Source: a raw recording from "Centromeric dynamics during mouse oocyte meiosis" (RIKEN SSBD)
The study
A collection of confocal time-lapses of mouse oocytes in meiosis, concerned with SUMO, PIAS ligases, Sgo2 and PP2A at centromeres and with centromeric cohesion. Oocytes with and without Sgo2 express either mNeonGreen-CENP-C or a PIAS1-CENP-C fusion.

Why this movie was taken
It is one recording of many, not chosen for what it shows, and may be uneventful. The oocyte is Sgo2+/+ and expresses mNeonGreen-CENP-C without PIAS1, so it probably serves as a control. Left panel: fluorescence, a maximum projection of 21 planes 1.2 µm apart, so depth is lost and objects can overlap; green is mNeonGreen-CENP-C (CENP-C targets kinetochores), magenta is H2B-mCherry (chromosomes). Right panel: transmitted light, middle plane only. Each field is 30 µm wide (0.068 µm per pixel). 243 frames, about 1.81 min apart, cover 0 to 437.5 min; the meiotic stage at time 0 is not recorded. It is one of two recordings in the session, probably consecutive parts. Whole-field jumps are probably microscope re-centring. One frame is missing and black. Images are smoothed, gamma 0.8, with fixed contrast; bleaching is uncorrected. No treatment is stated.

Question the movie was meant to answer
How do the chromosomes and the CENP-C signals on them behave over time in an oocyte that has Sgo2?

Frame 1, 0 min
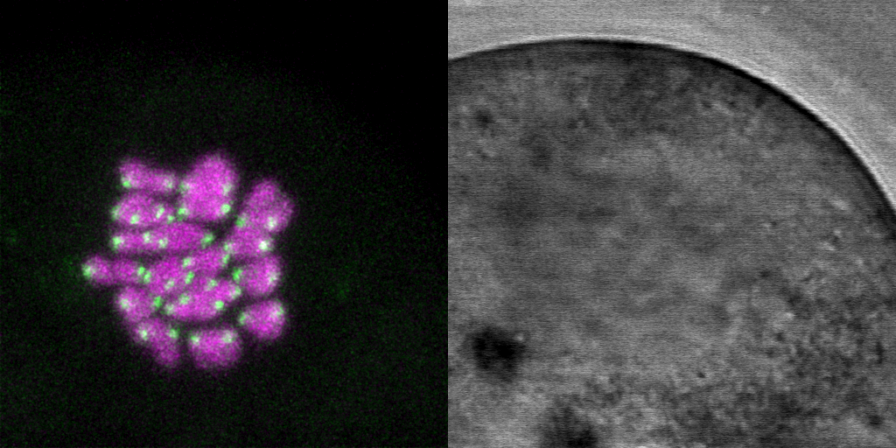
This is a mouse oocyte carrying out meiosis I, the division that separates homologous chromosomes. Each of its 20 bivalents is a pair of homologues linked by crossovers and by cohesin along the arms. The two sister kinetochores of each homologue normally act as one unit, so a bivalent pulled toward both poles carries CENP-C at its two ends. At anaphase I, separase cleaves arm cohesin, while Sgo2 with PP2A protects centromeric cohesin, keeping sisters paired until meiosis II. This oocyte has Sgo2 and lacks the PIAS1 fusion, so it probably shows the normal behaviour against which tethering a SUMO ligase to centromeres is judged.

The oocyte now appears to be in prometaphase I. H2B marks condensed, separate chromosomes with no nucleus visible around them, so the envelope has probably already broken down. Many are elongated bodies with CENP-C foci at opposite ends, as expected of intact bivalents, and several lie roughly parallel, suggesting that an unlabelled spindle is already stretching them along a common axis. They still fill a cluster about 14 µm across in both directions rather than a narrow plate, so alignment looks incomplete, though the projection stacks bivalents from different depths. About 40 CENP-C foci can be resolved, the number expected if 20 bivalents each show two fused sister-kinetochore pairs. Most closely paired foci are therefore probably neighbouring bivalents rather than split sisters.

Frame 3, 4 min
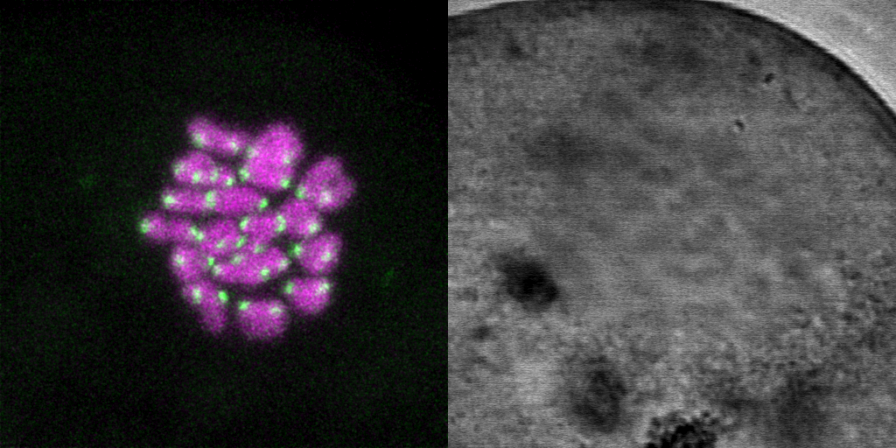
The oocyte is still in prometaphase I, and its bivalents hold their arrangement while individual kinetochores shift slightly. The cluster stays about 14 µm across and nearly every chromosome keeps its neighbours, so congression made no visible progress in 4 min. CENP-C foci remain at the ends of many H2B-marked bodies and no homologues part, as expected while arm cohesin is intact.

The cluster moves mostly with the cell boundary, so this is largely whole-oocyte or stage drift. It also turns clockwise by several degrees almost as one body, which could be the oocyte rolling or the spindle turning.

Within the long upper-left body, two inner CENP-C foci about 1 µm apart merge into one spot. This body probably contains two bivalents lying end to end, and their facing kinetochores now overlap in projection. Microtubule pulling could move them that far, but so could the changing viewing angle.

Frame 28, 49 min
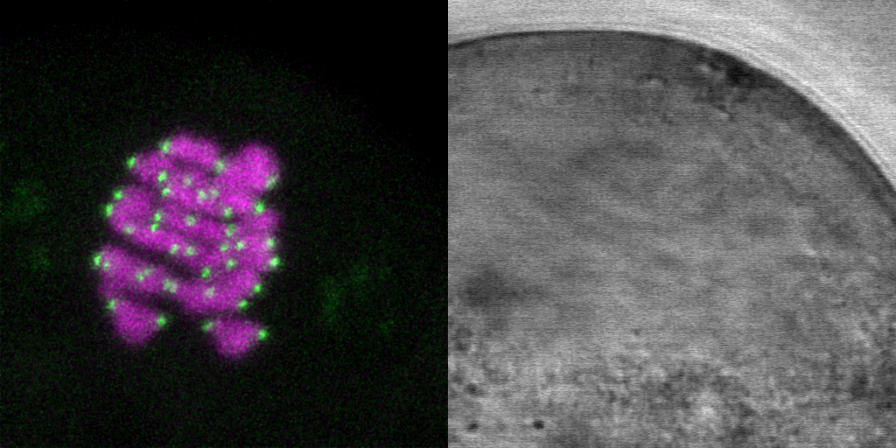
The bivalents are probably coming under stronger tension and gathering toward the spindle equator, although the oocyte is still in prometaphase I. The two lowest bivalents show it best: the gap between their homologous CENP-C foci grows from about 2.3-2.5 µm at 25 min to about 3.5-3.7 µm at 49 min, most quickly between 25 and 34 min. Their kinetochores now form drawn-out corners, probably because microtubules pull them poleward while crossovers and arm cohesin hold the homologues together. 

Over the same period, the cluster shortens along the bivalent axis from about 14.5 to 12.5 µm. Both changes could be partly apparent, because a spindle turning into the image plane would lengthen the bivalents and thin the cluster in projection. Congression remains incomplete: the two lowest bivalents still lie at different positions along that axis, and no homologues separate.

Diffuse mNeonGreen patches become clearer on both sides from 34 min, about 22 µm apart and roughly in line with the bivalents. They may mark spindle poles, which would support a bipolar spindle, but no pole marker confirms this.

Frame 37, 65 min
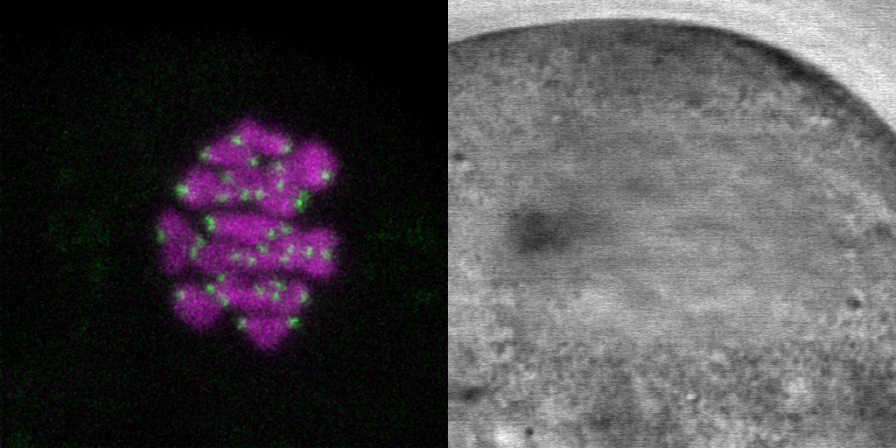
The spindle is probably turning inside the oocyte while its bivalents continue congressing in prometaphase I. Between 49 and 54 min, the bivalents swing from sloping by about 15° to nearly level, and the two diffuse mNeonGreen patches turn with them. The patches remain about 22 µm apart and in line with the bivalents, which strengthens their reading as spindle poles. Granules near the cortex barely shift during the turn, so rolling of the whole oocyte is less likely.

The bivalents now form parallel rows along that axis. The two lowest move closer together along it, from about 6.7 to 4.6 µm apart, with most of the change after 61 min, probably as kinetochore and chromosome-arm forces push and pull them toward the equator. Other bivalents still jut toward each pole, so the cluster stays about 12 µm deep and no plate has formed. The lowest bivalent keeps its CENP-C foci about 3.5 µm apart, consistent with sustained tension and intact arm cohesion.

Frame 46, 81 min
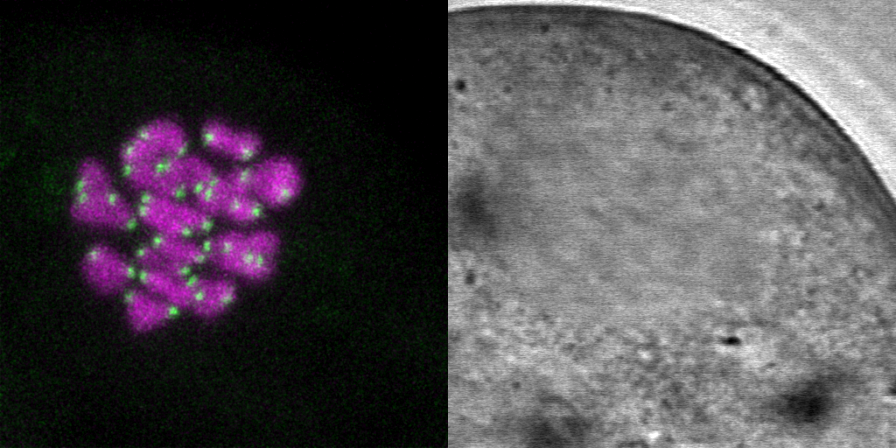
The spindle is probably turning again and tipping in depth, so its bivalents look looser while the oocyte remains in prometaphase I. From 65 to 72 min the parallel bivalents swing from nearly level to about 25-30°, and the presumed pole patches tilt the same way, as do faint streaks in the granule-poor zone that may be spindle fibres. 

The cluster stays about 11-12 µm deep along its axis until 76 min, then spreads to about 14 µm by 81 min. Over the same minutes the presumed pole patches draw in from about 22-23 to 18 µm apart, and several bivalents open into an arc around a gap, as a disc or ring of bivalents would when seen obliquely. Tipping therefore probably explains much of the spread. Real oscillation or re-sorting by microtubules may add to it, since several bivalents stand clear on either poleward side. Several keep CENP-C at both ends, so this is not anaphase.

The lowest bivalent's homologous foci draw in from about 3.6 to 3.0 µm after 76 min, which the same tipping would produce, though eased tension is possible.

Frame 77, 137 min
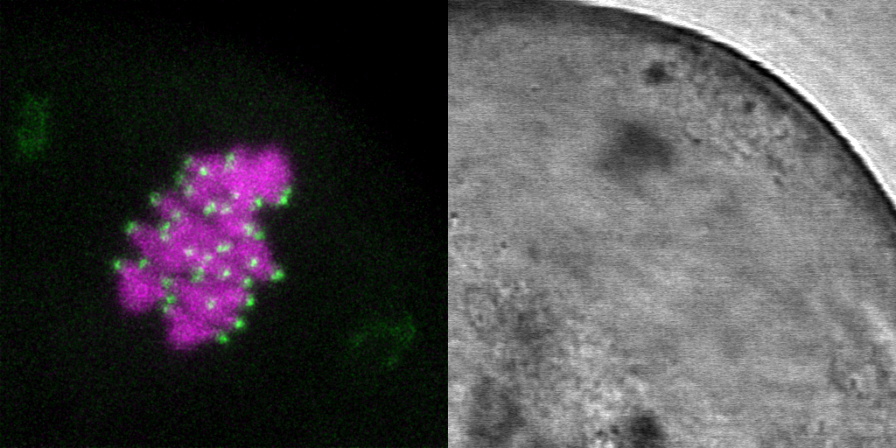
The bivalents come to look like a metaphase I-like plate, probably because the spindle both levels into the image plane and tightens their alignment. From 90 to 108 min, the bivalents still lie end to end in parallel rows, about 13 µm deep along the axis. By 119 min they have interlocked side by side into a belt about 10-11 µm deep, with CENP-C foci on pointed tips facing both poles.

The presumed pole patches move from about 19 to 26 µm apart between 108 and 119 min, reaching about 27 µm by 128 min. Levelling alone could part the patches and thin the belt together, because a disc-shaped plate looks thickest when tilted. Spindle elongation and firmer kinetochore attachments, pulling outlying bivalents inward, could produce the same pair of changes, and a projection cannot separate the two.

Plate and patches then turn together to about 30° by 128 min and hold there, consistent with spindle rotation. Alignment remains ragged, with many foci inside the belt, partly from overlap in depth. No homologues separate, so arm cohesin is probably intact.

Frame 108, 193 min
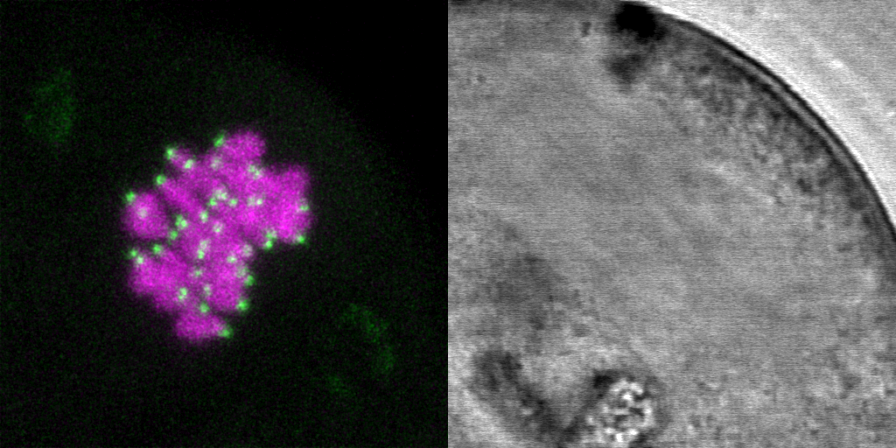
The oocyte is holding its bivalents in a loose metaphase I-like arrangement on a spindle that shows no further lengthening. The presumed pole patches stay about 25-29 µm apart, while the axis rocks between roughly 20° and 37°. Between the outermost CENP-C foci, the belt measures about 9-11.5 µm along this axis, with no steady thinning.

The belt loosens into tilted rows by 155-166 min, after the patches have drawn in to about 25-26 µm, and closes up by 175-177 min as they part to about 28 µm, so part of this is probably the spindle tilting in depth. Individual bivalents still appear to move: one juts toward a pole at 184-193 min. It appears to keep CENP-C at opposite ends about 4 µm apart, consistent with a stretched bivalent oscillating under opposing microtubule pulls rather than homologues separating.

No anaphase begins during these 56 min, so arm cohesin is probably intact and separase inactive. Checkpoint signalling from imperfect attachments could explain the wait, as could slow APC/C activation, which is typical of mouse oocytes; neither is reported here.

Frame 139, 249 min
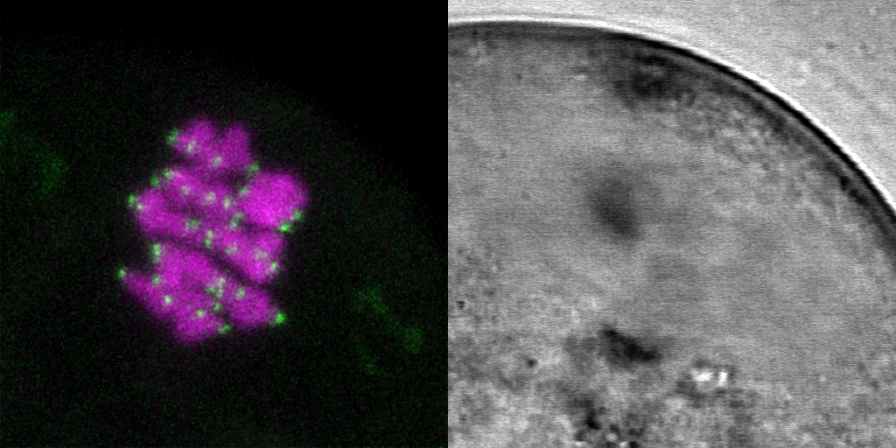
The oocyte is still in a metaphase I-like state, with bivalents held between opposing pulls and no anaphase. They come into their best order by 221 min, when CENP-C foci line one poleward face in a shallow arc, then spread into looser rows with drawn-out tips by 240-249 min. The clefts opening between the rows run along the spindle axis, so they separate neighbouring bivalents, not homologues. Sister and arm cohesion are probably intact.

The belt measures about 12 µm deep at 202 min, 10 µm at 221-231 min and 12 µm again at 249 min. The presumed pole patches change the opposite way, from about 25 to 28 and back to 25-26 µm apart, as the axis rocks from roughly 20° to 36° and back. A spindle tilting in depth could produce both changes, because a disc-shaped plate looks thicker when not edge-on. Real bivalent oscillation probably also contributes.

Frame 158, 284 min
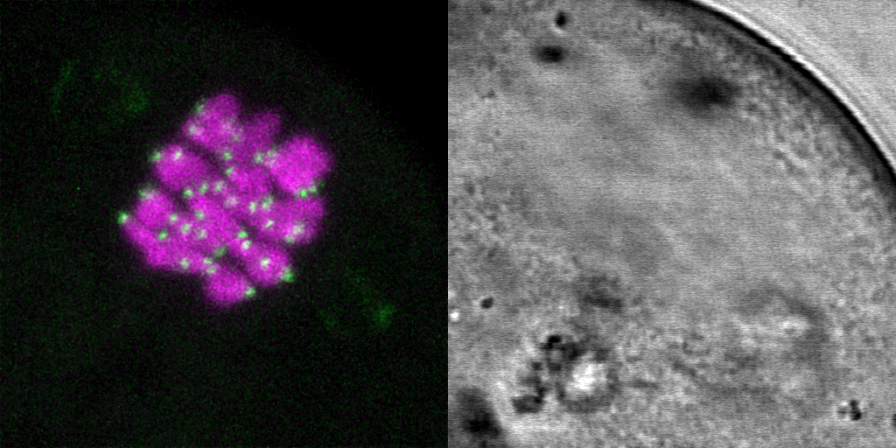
The oocyte still holds its bivalents under opposing pulls in a metaphase I-like state, on a spindle that turns again but does not segregate them. Between 255 and 260 min the bivalent rows and the presumed pole patches swing together from about 25° to 40°, then rock between roughly 30° and 40°. Their matching turn supports one connected spindle, although changing granules make oocyte rolling hard to exclude.

The presumed poles also draw in, from about 26 µm apart at 255 min to 21-25 µm by 268-284 min, while the belt stays about 12 µm deep. The spindle is probably tilted further in depth, or has shortened, so the thick belt need not mean poor alignment. Rows part along deep clefts at 268-278 min, then pack closer as bivalents shift past their neighbours or the view changes. CENP-C remains on both poleward faces, and no gap opens across the equator, so arm cohesin is probably intact.

The chromosomes stay about 11-12 µm from the nearest visible cortex, with the spindle roughly parallel to it. In mouse oocytes, actin usually carries one pole toward the cortex before anaphase I; no such approach is visible here, though movement in depth would be missed.

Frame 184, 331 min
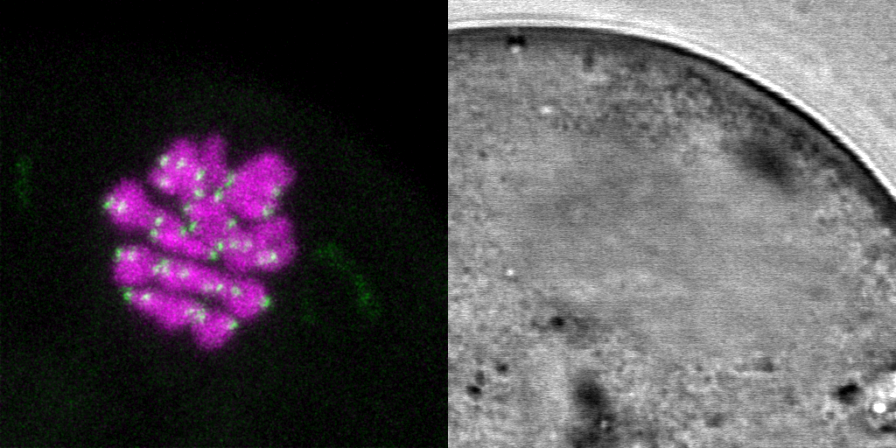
The oocyte still holds its bivalents in a metaphase I-like state, while the spindle turns without beginning to separate them. The axis between the presumed pole patches rocks between about 30° and 38° until 315 min, then swings to roughly 17° by 331 min, and the bivalent rows turn with it. The nearest cortical tangent turns by a similar amount and the cluster centre stays about 12 µm from it, so the spindle remains nearly parallel to the cortex and neither pole clearly approaches. A granule cluster near the cortex does not turn with the spindle, so in-plane rolling of the oocyte alone is a poor explanation.

The rows part along the axis by 307-315 min, partly close at 324 min and reopen by 331 min. The longest carry CENP-C along their length as well as at both ends, so each probably contains more than one bivalent end to end, or bivalents overlapping in depth. The belt measures about 12-14 µm along the axis, deepest at 304-318 min, with no equatorial gap. Arm cohesin therefore probably still resists microtubule pull.

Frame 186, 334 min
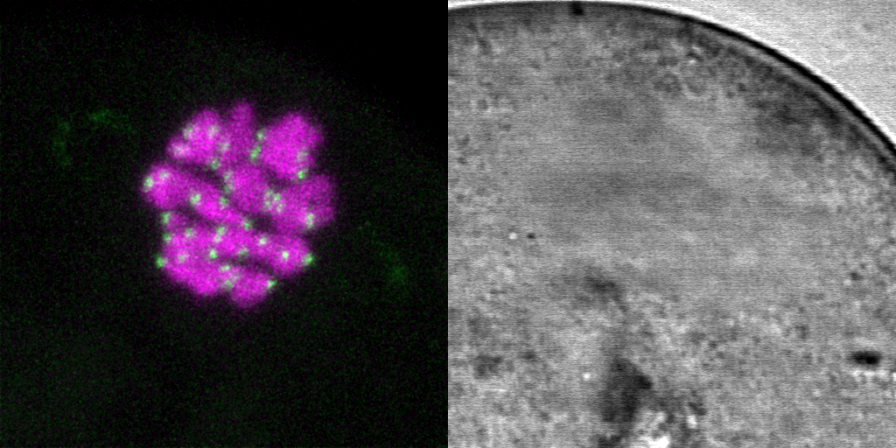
The bivalents rapidly change how they overlap while staying under opposing pulls, so the oocyte remains in a metaphase I-like state. Most of the change is at the lower edge of the belt. The cleft between the two lowest rows closes on one side by 333 min, and CENP-C foci that were strung along the upper of these rows spread across its width by 334 min. This supports my reading that the long rows contain several bivalents rather than one stretched chromosome. Microtubules may be shifting them individually, but a small turn in depth or about the spindle's own axis would rearrange their overlaps as well, and nothing here decides between the two.

The presumed pole axis steepens from about 17° to 24°, and an upper bivalent group turns similarly, but the lowest rows do not, so this is not a clean in-plane rotation of the whole spindle. That upper group keeps its opposing CENP-C foci about 3.2 µm apart, and the belt stays about 12 µm deep. Tension therefore appears sustained, with no sign yet of homologues separating.

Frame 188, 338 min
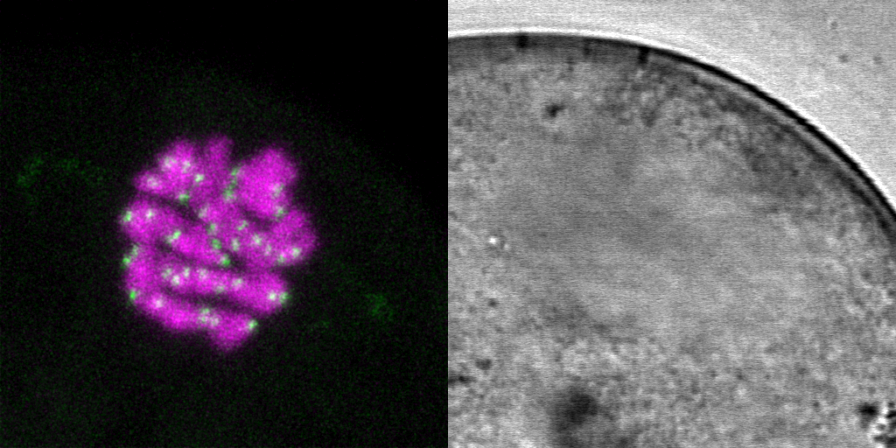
The oocyte remains in a metaphase I-like state. The crowding of its lowest bivalents proves reversible, which suggests rocking rather than lasting re-sorting. At 336 min the two lowest rows are still pressed together on one side, but by 338 min a cleft separates them along almost their full length, and the CENP-C foci spread across the upper row at 334 min lie nearly in line again. Small sideways movements or a brief turn in depth would explain a change undone within about 4 min better than bivalents trading places.

The lowest row carries CENP-C at both ends and a tight group between them, still consistent with two bivalents end to end with facing kinetochores. The belt stays about 12 µm deep, and the presumed pole axis remains near 22-25°. No gap opens across the equator, so arm cohesin probably still holds. The cluster's overall displacement follows the cell boundary and is not chromosome transport.

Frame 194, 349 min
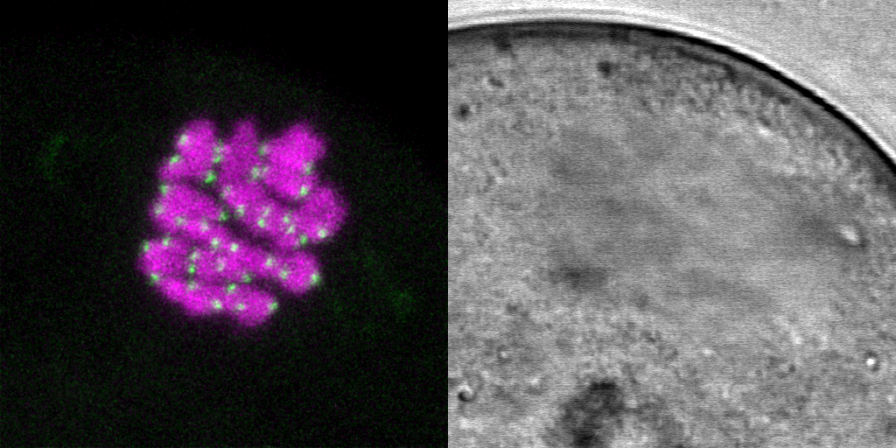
The oocyte remains in a metaphase I-like state. Its bivalents quickly change how they overlap, then hold the new arrangement. Most of the change falls between 338 and 342 min: the lowest rows press together, CENP-C foci in the row above spread across its width, and a diagonal cleft opens between the middle and upper groups. That cleft persists to 349 min, while the lowest one reopens only at one end, so the recovery I described at 338 min was brief.

Because many bivalents change together while the presumed poles stay about 24-25 µm apart and the belt about 12 µm deep, the spindle may be rolling about its own long axis. Individual sliding, or oocyte rolling as granules enter and leave the focal plane, could also contribute.

Two upper bodies show CENP-C at opposite edges about 3 µm apart, as stretched bivalents would. No gap opens across the equator, so homologues are probably still linked.

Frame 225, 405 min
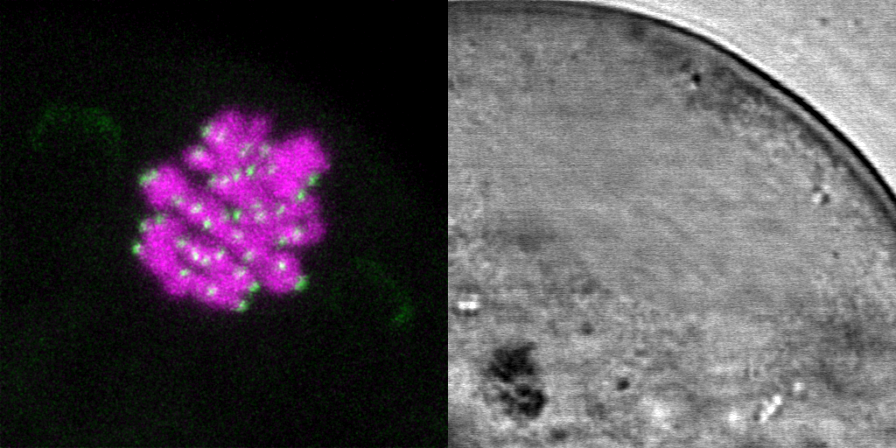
The oocyte still holds its bivalents in a metaphase I-like state on a spindle whose broad poles stay recognizable. From 358 min one presumed pole patch again appears as an arc, as it did briefly around 334-342 min; it is about 6 µm across by 405 min, and a fainter arc outlines the opposite end by 396-405 min. Both curve away from the chromosomes, and faint fibre-like streaks in the granule-poor zone run along the same axis. Hollow arcs and rings like these have recurred since the belt first formed, which strengthens the pole reading and fits the broad, centriole-free spindles known in mouse oocytes, although what carries the mNeonGreen there is unknown.

The bivalents part into distinct rows by 358-376 min, then the upper groups pack together by 396-405 min as the lowest clefts partly close. Pole patches and rows rock together between roughly 29° and 38°. One upper body keeps its opposing CENP-C foci about 3-4 µm apart. The belt remains 12-13 µm deep, with no equatorial gap and no approach to the cortex, so homologues are probably still linked under tension.

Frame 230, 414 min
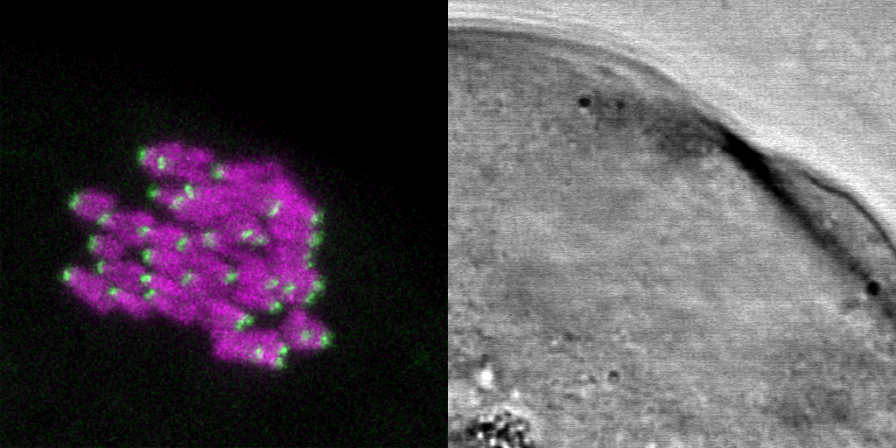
Anaphase I has probably begun: homologues appear to be coming apart after more than four hours of little progress. The CENP-C-bearing chromosomes hold a depth of about 12-13 µm until 410 min, then stretch along the spindle axis to about 16 µm by 412 min and 19 µm by 414 min, exceeding any earlier oscillation. H2B dims as they spread, probably because they overlap less. Separase cleavage of arm cohesin would explain the sudden release.

Chromosomes stretch out toward both poles with CENP-C at their leading tips, but many remain between and no equatorial gap divides two sets, so separation is not proven. Several close pairs of foci could be sister kinetochores still held together, as Sgo2 protection predicts.

The pole patches start to fade at 409-410 min, just before the chromosomes spread, and are almost gone by 412-414 min, suggesting the poles reorganize with the switch into anaphase. The nearby cortex abruptly bulges at 414 min, facing the chromosomes. In mouse oocytes the polar body protrusion first appears during early anaphase I and not before it, driven by actin once Cdk1 is inactivated [PMC6168559], so this is probably polar body formation, although blebbing or damage cannot be excluded.

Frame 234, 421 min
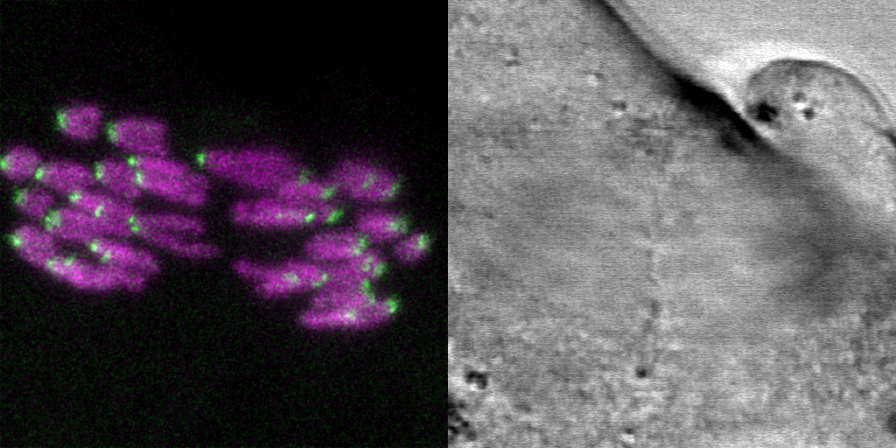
Anaphase I is now clear: homologues are separating into two sets, probably because separase has cleaved arm cohesin. The leading chromosomes spread to about 28 µm by 419 min and then slow, but trailing ones catch up, so the centres of the two sets keep moving apart at about 1 µm/min, from about 12 µm at 416 min to 19 µm at 421 min. Thin H2B-marked arms still bridge the equator at 418-419 min and have mostly parted by 421 min.

CENP-C leads most chromosomes poleward while their arms trail. The CENP-C foci rise from about 40, the count since prometaphase, to about 60 by 419-421 min, many in pairs about 0.6 µm apart. Sister kinetochores that looked fused are therefore now resolved, yet stay paired and travel to the same pole, as expected if arms are released but Sgo2-PP2A keeps centromeres joined. At least one chromosome shows two arms splaying behind a common CENP-C site. One upper body lags at the equator with CENP-C at both ends, which move from about 6 to 7 µm apart. It may be a late-resolving bivalent or overlapping chromosomes.

One set nears the cortex beside the bulge, which rounds up over a narrowed base. This supports polar-body-related contractility over damage, though the bulge contains no visible chromosomes. A fine granular line across the equator from about 419 min may mark the spindle midzone.

